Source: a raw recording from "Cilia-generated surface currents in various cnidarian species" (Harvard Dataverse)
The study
Live cnidarians of many groups (corals, anemones, corallimorpharians, zoanthids, octocorals, hydrozoans, scyphozoans, cubozoans and a staurozoan) were filmed after a concentrated suspension of fluorescent beads was applied, to trace any water movement along the body surface. There are usually three specimens or colonies per species, with no recorded treatments or controls.

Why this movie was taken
It is one of the recordings of the zoanthid Parazoanthus axinellae (colonial polyps, each with an oral disc fringed by tentacles), specimen #2, with 63-75 µm beads. It is a single-view, magnified colour-camera video under red fluorescence lighting. Beads are bright dots, clumps or clouds, and discs when out of focus; glow enlarges them. Cilia are not labelled and no tissue stain is recorded. The round black border is the edge of the optics. The excerpt, chosen for a steady view, runs from 12.0 to 61.9 s of a 219 s video: 300 frames, 0.1668 s apart, one in five kept. Scale, animal orientation and bead application time are unknown. Beads can also move by sinking, leftover flow or the animal's own movements, and can stick in mucus; view shifts and focus or brightness changes can come from the camera or operator.

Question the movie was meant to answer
Do beads move along the surface of this animal, and if so where, in what direction and how?

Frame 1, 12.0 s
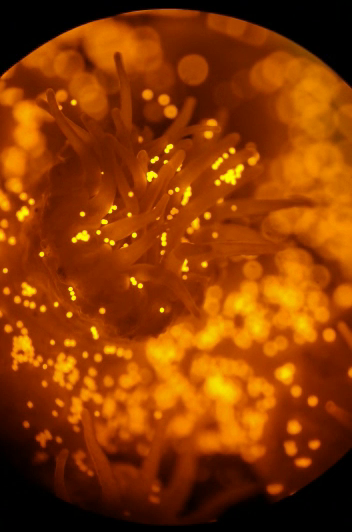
This is a colony of *Parazoanthus axinellae*, whose polyps share a sheet of basal tissue. Each polyp is a water-filled sac held up by fluid pressure and shaped by muscle, with slender tentacles around an oral disc and a central slit-like mouth. In zoanthids and related anthozoans, the outer epithelium carries cilia and secretes mucus, while stinging cells arm the tentacles. Beating cilia can move water and mucus over the surface to clean it, bring food to the mouth or renew the water next to the tissue. The beads test whether such transport occurs here, and along which routes.

The main polyp is open, with its tentacles extended in several directions, so the bead load has not made it close. Tentacles at the edges of the field probably belong to neighbouring polyps. Sharp beads lie singly, in short rows and in clumps among the tentacles, and some appear to rest on them, perhaps held by mucus. Far more are heaped outside the crown, probably on the colony surface or substrate between polyps, although defocus hides what supports them. The rows could reflect ciliary paths, but settling or sticking would also produce them. A single frame cannot show whether any bead is being carried.

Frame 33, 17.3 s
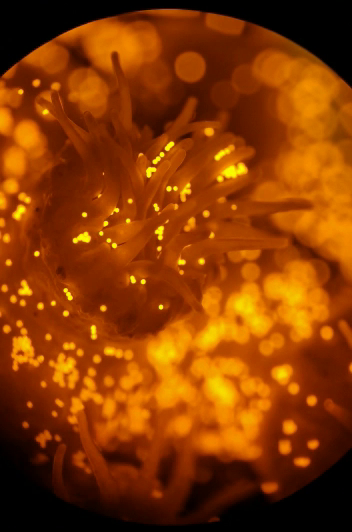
Water is moving past the outer part of the crown, while most beads among the tentacles stay put. Three blurred beads near the tentacle tips travel as a group along one side of the crown, pass the tallest tentacle and reach the neighbouring forked pair at a nearly steady pace of about four bead widths per second. A sharper bead crosses that pair in the same general direction at about half the speed. Their shared course and kept spacing suggest drift in a common current, not rolling on tissue. Cilia could drive it, but leftover flow or sinking could too, and the slower bead may simply lie in a different layer of water.

Much slower movement is also under way at the polyp's surface. On its outer flank, several beads creep away from the crown by up to about one bead width, too little to separate sliding mucus, cilia and moving tissue. Within the crown, one bead appears to slip into the row along a tentacle, while at a dark gap between tentacle bases the tissue edges begin to close over a bead on the rim. A few tentacles bend slightly and a clump near their tips tightens, so muscle can shift beads without ciliary transport. The polyp stays open.

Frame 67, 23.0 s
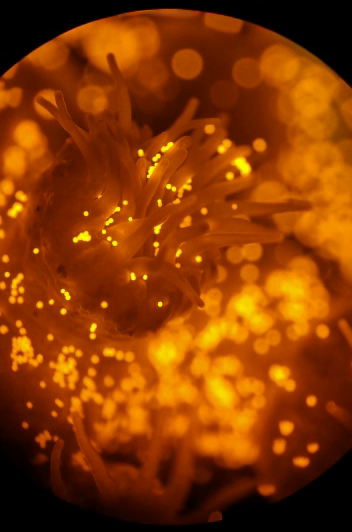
The water current along the outer crown persists, carrying new beads in the same direction as before. The earlier group passes the forked pair and leaves the view. Another bead then emerges near a tentacle farther back, passes behind the tallest tentacle and follows at a nearly steady pace, a little slower than the group and more blurred as it changes depth. The slower bead beside the forked pair keeps moving at about a third to half their speed. This spread of speeds fits layers of water moving at different rates, probably slower near tissue. Cilia and leftover flow both remain possible drivers.

On the opposite side, a bead appears beside a loaded tentacle tip and edges outward, while the nearby row thins and the clump compacts. It may have been shed from that row, helped by small tentacle movements.

Beads on the outer flank keep creeping away from the crown, by up to about one bead width. Deeper in the crown most beads hold position, but the dark gap between tentacle bases narrows, so beads along its rim become partly hidden. No bead is clearly carried inward, and the mouth cannot be picked out, so travel toward it cannot be judged directly.

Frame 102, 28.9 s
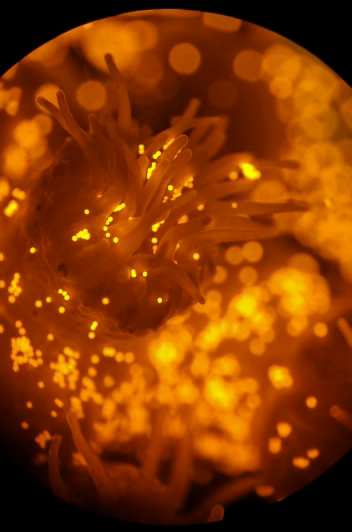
The polyp is rearranging part of its crown by flexing tentacles, and this accounts for most of the bead changes there. Around the loaded tentacle, the bright clump shifts outward with the tentacle, a neighbouring tip comes into view, and the tentacles behind bend and crowd together. Several beads disappear: a single one early, the outward-edging one dimming by about 26 s, then a pair that merges and shrinks behind tissue. Some were probably covered; others may have dropped away. The upper end of the nearby row is likewise partly hidden. At the narrowing gap between tentacle bases, a bead from a nearby tentacle comes to lie against those on the rim, as the closing tissue brings them together. On the outer flank, beads creep outward by another half to one bead width.

Water beyond the crown keeps moving. A bead at the far edge travels steadily in the earlier direction, ending slightly faster, while others pass behind the forked pair. On the clump side, a tiny bright speck, smaller than the beads, moves obliquely toward the crown at roughly half that speed; it could be a fragment, a small swimmer or a sinking particle in a different flow path. None of this faster travel follows tissue closely enough to implicate cilia.

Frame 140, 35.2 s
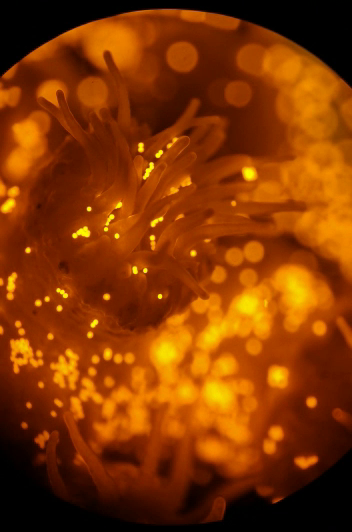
Water keeps drifting around the open crown, and its speed now clearly varies with place. Behind the crown, a defocused bead heads toward the tallest tentacle but slows to roughly half its starting speed, perhaps because the crown obstructs the flow, the bead drifts into a slower layer or it nears a surface. Other beads continue past the tallest tentacle and forked pair. On the clump side, the obliquely moving speck does not reach the crown. It passes outside the tentacle tips and over the bead heap at a steady, faster pace, while heaped beads barely move. It is therefore suspended in water, not riding the surface; sinking in a side current or a curved flow could explain its path.

The tentacles keep flexing slightly, and one tip bends into view beside the upper row. The bright clump becomes compact and its dim neighbour disappears, through covering, rotation or loss. At the tentacle bases, the gap closes to a narrow crevice. One bead moves toward the line of beads there while its nearest neighbour keeps pace with the tissue, and beads on the crevice rim are partly covered. This is local gathering of beads, but tissue closing over them explains it at least as well as cilia. On the outer flank, beads creep outward by about a bead width.

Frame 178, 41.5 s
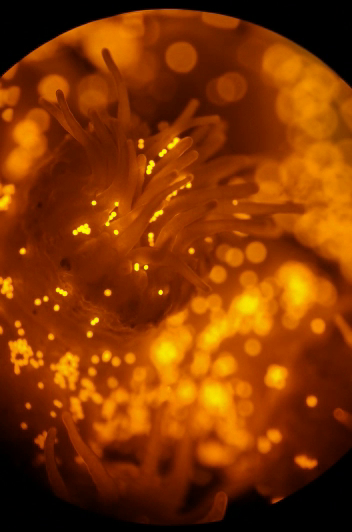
The polyp keeps repositioning its tentacles, and this accounts for most bead changes in the crown. The bright outer clump dims, flattens and is mostly lost behind a tentacle from about 37 s, so covering and defocus fit better than transport. Meanwhile a neighbouring tentacle brings an edge lined with beads into clearer view, including one near its tip. Inner beads shift in roughly the same direction, consistent with flexing of the polyp body, but those at the crevice between tentacle bases draw closer together and at least one is lost from view as the tissue closes. On the outer flank, beads creep outward by about one bead width while dark marks on the nearby tissue hold still or shift the other way. Sliding over the surface, perhaps in mucus, is therefore likely there; whether cilia drive it cannot be seen.

Surrounding water keeps moving: another blurred bead passes behind the forked pair and leaves at a nearly constant pace. The bead that had been slowing behind the crown comes almost to rest beside other still discs, as it would on settling or sticking. Over the heap, the tiny speck continues obliquely, but its path bends sideways. That weakens simple sinking and suggests curved flow, although debris or a small swimmer would be a poor tracer.

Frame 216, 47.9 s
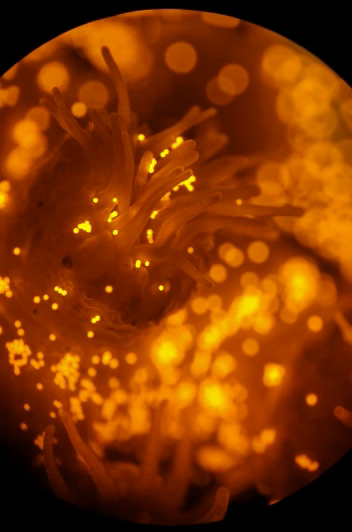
The polyp keeps flexing its tentacles, and this changes which of the attached beads can be seen. From about 44 s a compact, branching group stands out at the tip of the tentacle whose bead-lined edge had come into view. It grows out of the beads already at that tip, so the tentacle is probably turning to show more of them, though some may have gathered there. The bright outer clump lies on a different tentacle farther out and becomes completely hidden. Meanwhile the row lower on the upper loaded tentacle is progressively hidden, and a neighbouring pair turns into one visible bead, as expected if tissue rotates or overlaps. A bent tentacle farther back straightens outward.

Inner beads mostly shift together by less than a bead width or so. At the crevice between tentacle bases, however, one bead moves in against those already lodged there, leaving its former neighbour behind. Tissue folding could carry it, and the mouth cannot be located to say whether the crevice leads there. On the outer flank, one bead creeps outward by about a bead width, farther than its neighbours, so sliding mucus or cilia remain possible there.

Water still flows behind the crown: a dim bead drifts toward the tallest tentacle and is lost, then a sharper one emerges beyond it near the forked pair. Their paths line up at a similar speed, so they are probably the same bead.

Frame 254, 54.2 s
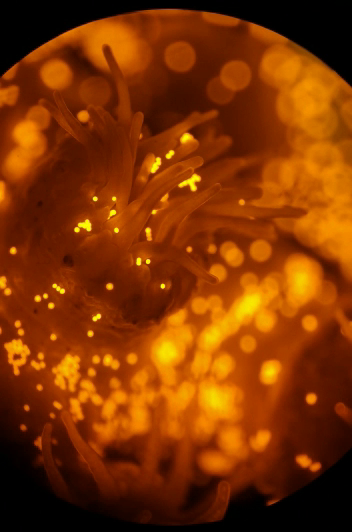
Water keeps flowing behind the open crown. The bead that had emerged beyond the tallest tentacle passes behind the forked pair at a nearly steady pace and leaves past its far side. A more blurred bead appears below it around 50 s and heads the same way at roughly half the speed before blending into the background beads, again fitting layers that move at different rates. By 54 s another bead comes into view between the tallest tentacle and the forked pair.

Within the crown, a tentacle straightens and swings across the lone bead beside it, which is progressively hidden rather than carried off. The upper row shifts outward, with its tip end moving farthest and blurring, as expected for beads stuck to a flexing tentacle. The branching clump largely holds its shape, which fits adhesion. At the crevice between tentacle bases, the bead that had just moved in shrinks to a sliver at about 51 s and is almost lost. The tissue edges probably cover it, though passage deeper into the crevice cannot be ruled out.

On the outer flank, a few beads creep outward by about half a bead width while close neighbours and nearby dark marks on the tissue barely move. Sliding mucus fits this better than uneven tissue stretch, with or without help from cilia.

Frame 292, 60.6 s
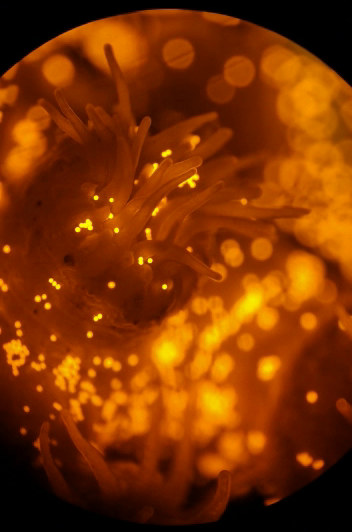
Water is still flowing behind the open crown, carrying the bead between the tallest tentacle and the forked pair on at a nearly steady pace. The bead passes behind the pair by about 55 s and has left by 60.6 s. Its route crosses open water, so it tracks a current but not what drives it.

Tentacle flexing again hides beads in the crown. The loaded row and the branching clump are partly covered as a neighbouring tentacle bends over them. A faint bead appears beyond the upright tentacle that had been hiding a lone bead; it is probably the same one uncovered, although slow drift is possible. In the crevice between tentacle bases, the two beads still showing are reduced to one by about 57 s as the edges close further. Covering or movement deeper could each explain that.

The outer flank gives the best evidence of surface movement: its outermost bead and a short chain creep outward by about one bead width and others by half or more, while inner beads edge the opposite way. Dark marks on the tissue beside them stay fixed over the same interval. The flank beads are therefore probably sliding over the surface, most likely in mucus; cilia could drive it, but they are not visible, and some body-wall deformation may add to it.

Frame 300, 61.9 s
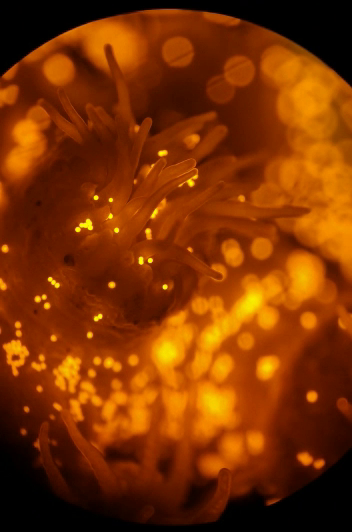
The polyp is still flexing its tentacles. Over this short interval, several tips on the loaded side shift slightly inward and sideways together. The bead pair at the tip end of the loaded row moves with them, and the branching clump slips a little further behind the overlapping tentacle. Shared motion again suggests that these beads are stuck to tissue, probably by mucus. The faint bead beyond the upright tentacle becomes somewhat clearer, which fits uncovering.

Beads deeper in the crown hold their spacing. On the outer flank, the outermost bead creeps outward by about a quarter of a bead width, close to its earlier pace, while most neighbours stay put. That steadiness is as expected of slow mucus sliding, with or without ciliary drive. No new bead is clearly seen drifting behind the crown, but the time is too short to say the current has stopped.

Overall, this excerpt shows drifting water, adhesion, tentacle movement, beads lost from view in a closing crevice and slow outward creep on the flank, but no demonstrated ciliary route to the mouth, which cannot itself be located.

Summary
The *P. axinellae* polyp stays open under a bead load, its tentacles flexing while water passes around the crown. From 12 to about 60 s, suspended beads drift behind the crown in one direction. The main stream falls from about four to about three bead widths per second by roughly 25 s and then holds steady, which fits a simply fading leftover flow poorly, although beads at different depths are being compared. Within the crown, tentacle bending carries, covers and uncovers beads. A bright outer clump is covered from about 37 s and does not visibly return; the branching group that stands out from 44 s is on another tentacle, among beads already at its tip. Deeper beads mostly shift together, two to four bead widths over the excerpt, as the polyp leans or deforms.

On the outer flank, small steps add up: the outermost tracked bead creeps outward about seven bead widths between 12.0 and 61.9 s, and groups near it also move outward. Dark marks on nearby tissue barely move or shift the other way. Slow sliding over the surface, probably in mucus, is therefore the likeliest reading, although body-wall deformation still contributes.

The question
Partly. Beads do move along or very near the outer flank: comparing 12.0, 23.0, 41.5, 54.2 and 61.9 s shows several creeping away from the crown, at about 0.15 bead widths per second for the outermost (roughly 10 µm per second if touching beads give the scale). Sliding mucus, with or without ciliary drive, could explain this; cilia are not visible. In corals, cilia are thought to carry particles both toward and away from the mouth (PMC7200650), so outward creep could be cleaning. Faster beads behind the crown (clearest at 17–23 and 48–60 s) cross open water, so they show a current of unknown origin. Beads in the crown are mostly held or moved by tentacles. A few gather at a crevice between tentacle bases, but the mouth cannot be located, so no route to it is shown.

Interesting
1. A gap between tentacle bases narrows to a crevice from 12 to 62 s. About eight beads lie at or near it at the start and only two remain visible at the end; one moves in, leaving its neighbour, and is almost lost at about 51 s. Closing tissue probably covers them, but swallowing is not excluded. I am confident of the losses, not the cause. Following the crevice until it reopens, or finding beads in the gut, would test it.

2. Flank beads bunch as they creep: between 23.0 and 61.9 s, trailing beads close on one that hardly moves. Uneven mucus sliding or local tissue contraction could do this. I am moderately sure of the motion, less of the cause. Tracking beads against tissue marks, with mucus stained and cilia imaged at high speed, would separate these.

3. Beads beside the heap near the neighbouring polyp shift toward the heap by about four to eight bead widths from 12.0 to 61.9 s, while one nearby holds almost still; a tentacle, probably of that neighbour, rises nearby over the same time. Shortening mucus strands, an expanding neighbour or weak flow could gather them. I am fairly sure of the motion, but defocus hides the cause. Mucus staining, side-view imaging and bead-free controls would help.

